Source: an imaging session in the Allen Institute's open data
# A motor cortex neuron that went quiet when rewards began, then partly came back

A mouse can learn within minutes to earn water with a single neuron, and this is usually described as turning the neuron up. The neuron in this session was, on average, never as active as it had been before it mattered. While no water was coming, it burst freely, with a mean fluorescence 61% above rest. When it was given control of the water spout and rewards began, it fell to 8%. About two and a half minutes later it started to recover, mostly in the first three seconds of each trial.

Learning here may have been the partial release of a cell that working for water had pushed down. Around it, the circuit dimmed after almost every drink, a few cells varied in opposition to it, and others switched on for a minute or two and then stopped. All of this comes from one session in one mouse, whose earlier training is unknown.

## The circuit and the task

Layer 2/3 of primary motor cortex is a recurrent network of excitatory pyramidal cells and inhibitory interneurons. It combines sensory and thalamic input and drives the deeper layers that send commands to the brainstem and spinal cord. The cells here lay 125 µm deep, at the top of that layer, in a 13-month-old male whose excitatory neurons made the calcium indicator jGCaMP8s. Fluorescence is an indirect measure of firing. It is given as a percentage above resting brightness, and differences between percentages are called points.

The experimenter outlined 36 cells, imaged about 19 times a second. Twenty-six showed clear calcium transients. Six showed essentially none and serve as a gauge of the background glow from surrounding axons and dendrites.

One cell, the conditioned neuron, drove a motorised spout. Each trial began with the spout withdrawing and, 0.2 s later, a tone. Fluorescence above a threshold then stepped the spout towards the mouth. Nine steps within 10 seconds brought it into reach, and a lick released water. After a reward, the next trial waited until the cell had briefly stayed below threshold, which seldom caused much delay. Steps followed the cell's fluorescence peaks by about 0.1 s throughout, which confirms both the cell's identity and the timing.

The session began badly. A nearly silent cell held control for 13 trials, in two short runs, and earned nothing. The experimenter then raised the laser power and switched to the cell described here, which earned 99 rewards in 115 trials over about 18 minutes. Trial numbers below count from that switch. The false start is valuable because it shows the eventual conditioned neuron, and its neighbours, before its activity had any consequence.

## The conditioned neuron was busiest before rewards began

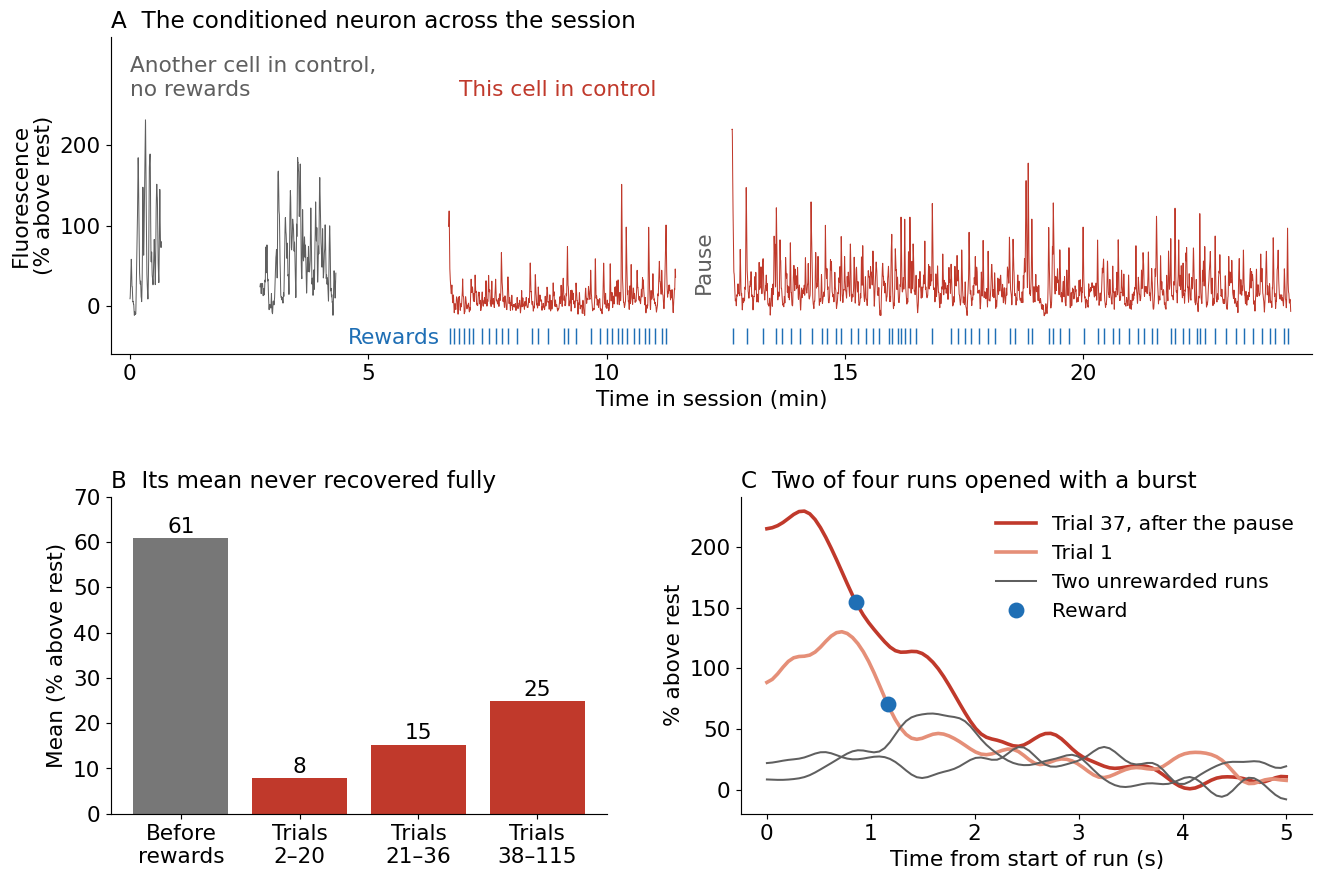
**The cell lost most of its activity when rewards began.** During the 135 seconds of unrewarded trials, it spent half its time more than 50% above rest. In trials 2–20 it spent 1% of its time there. Its mean level fell from 61% to 8%, then climbed to 15% in trials 21–36 and 25% in the rest of the session (16% if a slow rise in its baseline is discounted). No other cell lost as much, but the change was not its alone: three neighbours lost 21–31 points and one gained 19.

The change in laser power does not explain this. It doubled the brightness of the other cells, and with that doubling allowed for, the conditioned neuron's dimmest moments were the same before and after. Only its bursts had shrunk. The focal plane differed by about 3 µm, but when the tissue briefly returned to its earlier depth during trials 1–36, the cell still averaged only 11%. It may, however, have been chosen because it was having a busy spell, which would exaggerate the fall.

The openings of the two rewarded runs show that it could still burst as before. At the start of trial 1 the cell stood 101% above rest. At the start of trial 37, after a 70-second pause in the task, it stood 225% above rest. It otherwise exceeded 100% for less than 2% of the rewarded runs. Each time the cell brought in the spout within a second, and about three seconds later it was below 20%. A pause did not guarantee a burst, though: the two unrewarded runs opened at only 9% and 25%.

One reading is that this neuron fires when the animal is disengaged and is suppressed when it is working and drinking. Cells that prefer stillness are known deeper in motor cortex, where some layer 5B neurons fire less during movement because their membrane potential fluctuates less, while others receive extra excitation (Schiemann et al., 2015, Cell Reports). Whether this cell follows stillness, low arousal or simply time without water is unknown. Tones and spout steps continued through the unrewarded trials, and body movement and pupil size were not available.

## It came back early in the trial

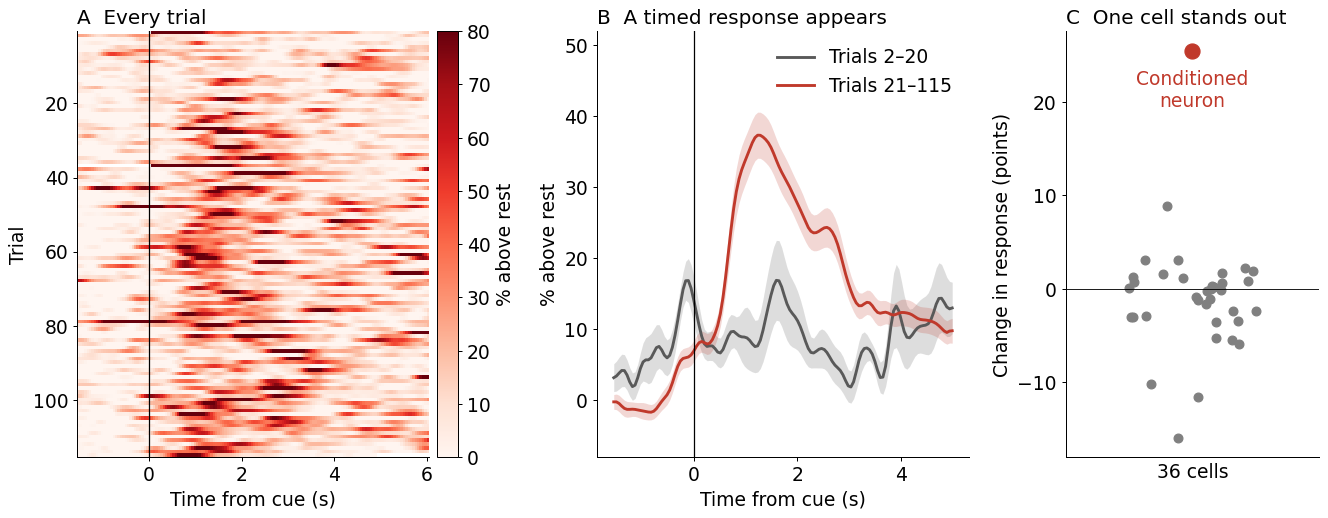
**A response early in the trial appeared within about 20 trials and then held.** In the unrewarded period the cell's bursts showed no detectable relation to the tone, although 11 trials make a weak test. In trials 2–20 its level 0.5–2.5 s after the tone was just 3 points above its level beforehand. From trial 21 onward the rise was 28 points, and it was positive on 78 of the 81 trials that followed a reward. Most of the change came from more activity after the tone (10% to 29%), and some from less before it (8% to 1%).

The transition fits best at trials 18–19 (p < 0.001 against shuffled trial order), and nearly as well up to about trial 24. The first two failures had come on trials 13 and 17. The response did not grow any further over the remaining 15 minutes. On average it reached half height at 0.7 s, peaked at 1.2 s and had largely faded by 3 s. Single trials were looser, with the middle half of their peaks spread from 1.2 to 2.6 s. That is far too slow for a simple response to sound, and slower than the rest of the field, which had recovered from drinking by about 0.3 s after the tone. It suggests an internally generated action or change of state.

The gain was selective. The conditioned neuron's response grew by 25 points, the next best cell's by 9, and the median cell's by none. Three cells lost 10–16 points. A uniform rise in excitability or background glow would not give this pattern, and the brain's average position changed by less than a micrometre across the transition. Nor is the response just the burst that any successful trial must end with: on trials that lasted beyond 2.5 s, it still grew from 0 to 24 points.

Daie and colleagues (2026, bioRxiv preprint), using this task, also found fast and sparse learning. Their conditioned neurons typically gained in the last second before reward and changed little early in the trial. This cell also gained in that last second, from 23% to 40%, as a rising threshold demands, but its early gain departs from their pattern. They also found that learning altered local connections, especially those of cells active before the trial starts. Such rewiring could supply a timed input here. The mouse could equally have learned to re-enter, briefly, a state in which the cell already fired.

**The cell's drive more than doubled while the success rate stood still.** The mouse won 18 of its first 20 trials and 81 of the remaining 95, with median times to bring in the spout of 5.0 and 4.6 s. The score hides the change because the experimenter raised the threshold in stages, from about 10% above rest in the first six trials to 40–50% from trial 37.

At the opening setting the cell hardly needed to fire. In a simulation of the spout, the imaging noise from the cell's quietest moments won every trial. It won at most about a third at the intermediate setting of trials 13–33, and none at the final one. While that intermediate setting stayed fixed, the real spout sped up from 1.3 steps per second in trials 13–20 to 2.0 in trials 21–33.

Judged by the final setting throughout, the cell would have produced 0.4 steps per second in trials 2–20, 1.1 in trials 21–36 and 1.5 thereafter, where success requires 0.9. The last increase largely reflects the slow rise in baseline, without which the rate stays at 1.0–1.2. The earliest rewards were therefore nearly free, and the timed response emerged after they stopped being free. That order fits learning driven by failure, although it could be coincidence in a single session.

## Drinking turns the circuit down

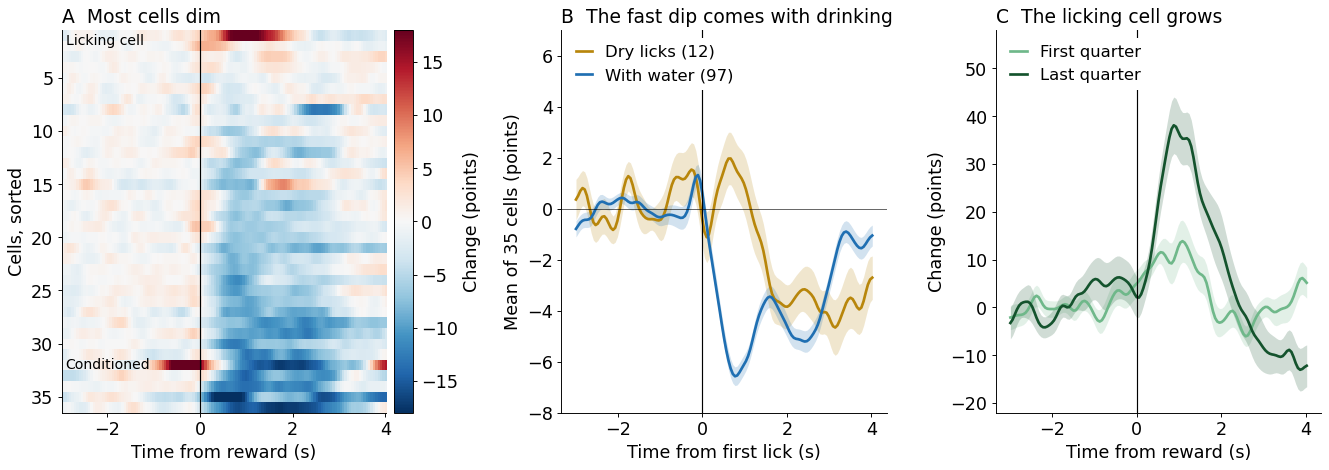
**Most of the field dimmed after water arrived.** Between 0.5 and 1.5 s after reward, 29 of the 36 cells were reliably dimmer than during the preceding wait, by comparison with randomly shifted recordings. The mean of the 35 unconditioned cells fell from 9.0% to 3.4% above rest, and it fell after 95 of 97 rewards. The dip was deepest at about 0.7 s, eased as licking ended and then deepened again. Licking typically lasted 0.9 s, but the field stayed low until just before the next tone, 3 s after the reward. The conditioned neuron dropped from 43%, in the burst that won the trial, to its resting level.

Part of this belongs to the surrounding tissue. The six outlines without transients dimmed by 4 points on average, and one by 8.5. Fifteen of the other 30 cells dimmed reliably more than that average, so the true number of suppressed neurons may be nearer 15 than 29.

Brain motion is an unlikely cause. Drinking shifted the tissue by about 0.7 µm sideways and 1.5 µm in depth. However, the dip was 5–6 points with or without a shift in either direction.

Tongue contact alone was not enough either. On 12 occasions the mouse touched the spout without getting water, and the field did not dim in the same window (a change of +0.6 points). It dimmed later, but eight of those attempts were followed by a real reward within about three seconds. Dry attempts comprised only one to three licks, so water and sustained licking cannot be separated. A plausible mechanism is that this patch of cortex loses its excitatory drive when the mouse stops whatever it does while waiting and settles to drink. Active inhibition would look the same, and no interneurons were recorded.

**One cell went the other way, and its response grew threefold.** It brightened by 18 points during drinking, which makes it look like a reward cell. But it also responded on 11 of the 12 dry attempts, by 29 points on average, so it probably follows the mouth or an accompanying movement.

Across the four quarters of the session its drinking response was 11, 5, 22 and 33 points, while the number of licks per reward stayed between six and eight. Much of the growth coincided with a slow sideways drift of the tissue, 4–5 µm in all, which could have brought the cell better into view. Against that, it gave responses above 50 points to dry licks early on, and a weak upward trend had begun before the drift. If the growth is real, a cell did not need control of the spout for its response to grow. A gradual change in how the mouse drank is one possible cause.

**The drinking dip carried over to the start of the next trial.** After a failure there was no drink and no comparable dip. In the 13 such trials after learning, the unconditioned cells entered the next trial at 8.8% above rest, against 4.7% after a reward, a difference that vanished after the tone. The conditioned neuron also started higher (median 9% against 1%), and three times it was already in a large burst. These trials were all won, in a median of 4.0 s against 5.1 s for wins that followed a reward, a gap that could be chance (p = 0.16).

The conditioned neuron reached about the same mean level after the tone either way, 26% after failure and 29% after reward. After failure, however, those three bursts had lifted its mean starting level to 21%, and it rose after the tone on only 7 of the 13 trials. This matters for what was learned. Because the tone nearly always came 3 s after water, the timed response could be a rebound from the drinking pause as much as a reply to the tone. If so, it is an acquired rebound, since the same rewards produced almost none in the first 20 trials.

## Opponents and short-lived participants

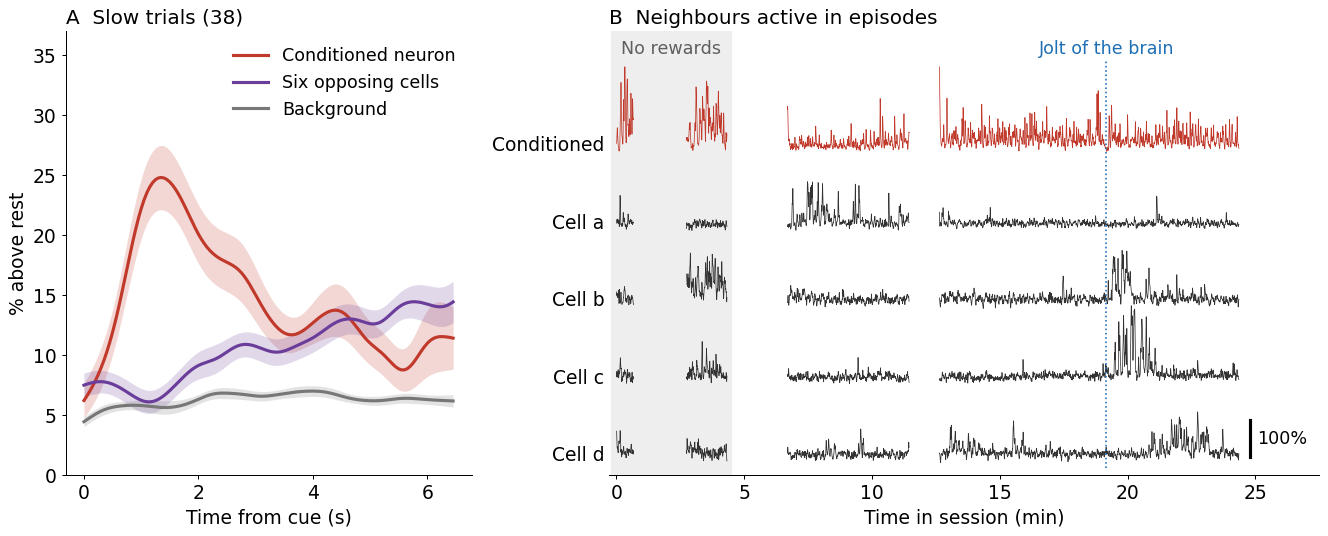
**A few cells weakly opposed the conditioned neuron both before and during conditioning.** Six cells, including the licking cell, were picked as the most negatively correlated with it in the unrewarded period. As a group they remained so in the rewarded trials, which played no part in choosing them. With the average time course of a trial removed, the correlation was −0.18, whereas none of 2,000 time-shifted comparisons went beyond −0.10. Three cells carried it, and the other three were by then uncorrelated. The background was, if anything, positively correlated with the conditioned neuron. The six cells dipped by about 4 points around its bursts, reaching their low 0.15 s before its peak.

Across all 35 neighbours, the pattern of correlations with the conditioned neuron partly carried over from the unrewarded to the rewarded period (r = 0.51). Some of its relationships thus predated conditioning.

The two sides also diverged when a trial dragged on. In the 38 trials after learning that lasted more than 6.5 s, the conditioned neuron fell from 20% early in the trial to about 10% at 4.5–6.5 s, although a trial is slow only if this cell stays fairly quiet. The opposing cells rose from 7.6% to 13.5%, and the background stayed at 6%. Two cells outside the group rose by 11–12 points, so this build-up was not peculiar to opponents. The group's early-trial activity also declined with learning, from 12.5% to 8.7%.

One guess is that these cells follow fidgeting or effort, which builds as the mouse waits and suppresses a neuron that prefers stillness. Trying harder would then work against the animal. Competition through shared inhibitory interneurons is another possibility. The evidence has limits, however. The group was no more active on failures than on slow successes, and its level did not predict the size of the conditioned neuron's early response from trial to trial. Both sides also varied weakly with brain displacement, although allowing for this left their opposition unchanged.

**Cells kept the sign of their responses, but some took part only in episodes.** Thirty-five of the 36 cells changed in the same direction at reward in both halves of the session, helped by the shared dimming (26 of 30 with the background subtracted). The sizes were less stable: they correlated at 0.67 between halves, against 0.92 between alternate trials.

Of 19 cells with at least ten large transients during conditioning, four packed them into one short episode far more tightly than chance would (each p < 0.001). The most striking was almost silent for the first 13 minutes of conditioning, produced 16 of its 19 transients in 95 seconds, and fell quiet again. The other three placed 50–71% of theirs within two minutes, an eighth of the recording. The conditioned neuron spread its transients as evenly as chance predicts.

The most striking cell still obeyed the task during its episode. It was 55% brighter than usual while the mouse waited, but only 6% brighter in the pause after drinking, so it had not simply become a brighter object. Nor was it a newcomer. It and one other had both been active in the second unrewarded run, and they resumed together, within about 20 seconds of an abrupt jolt of the brain. A third episode came about two minutes later, during the slow drift, and the fourth came early, while the tissue was stable. These cells may mark postures or movements that the mouse adopts, abandons and returns to, although a change of focus may have contributed. A two-minute sample could have classed any of them as a dependable task cell.

## What the session suggests

The measurements show a neuron whose activity changed more between unrewarded and rewarded trials than it did during training. Its mean fell by 53 points across that boundary and regained at most 17, concentrated early in each trial. Its neighbours partly kept their relationships to it, and most kept their dimming during drinking.

The interpretation, which remains a guess, is that the mouse solved the task by briefly recreating conditions under which this cell was already inclined to fire. It also carries a caution. Measured only from the first rewarded trials, this cell would appear to have been a quiet neuron that learning made active, when minutes earlier its average activity had been far higher than training ever made it.

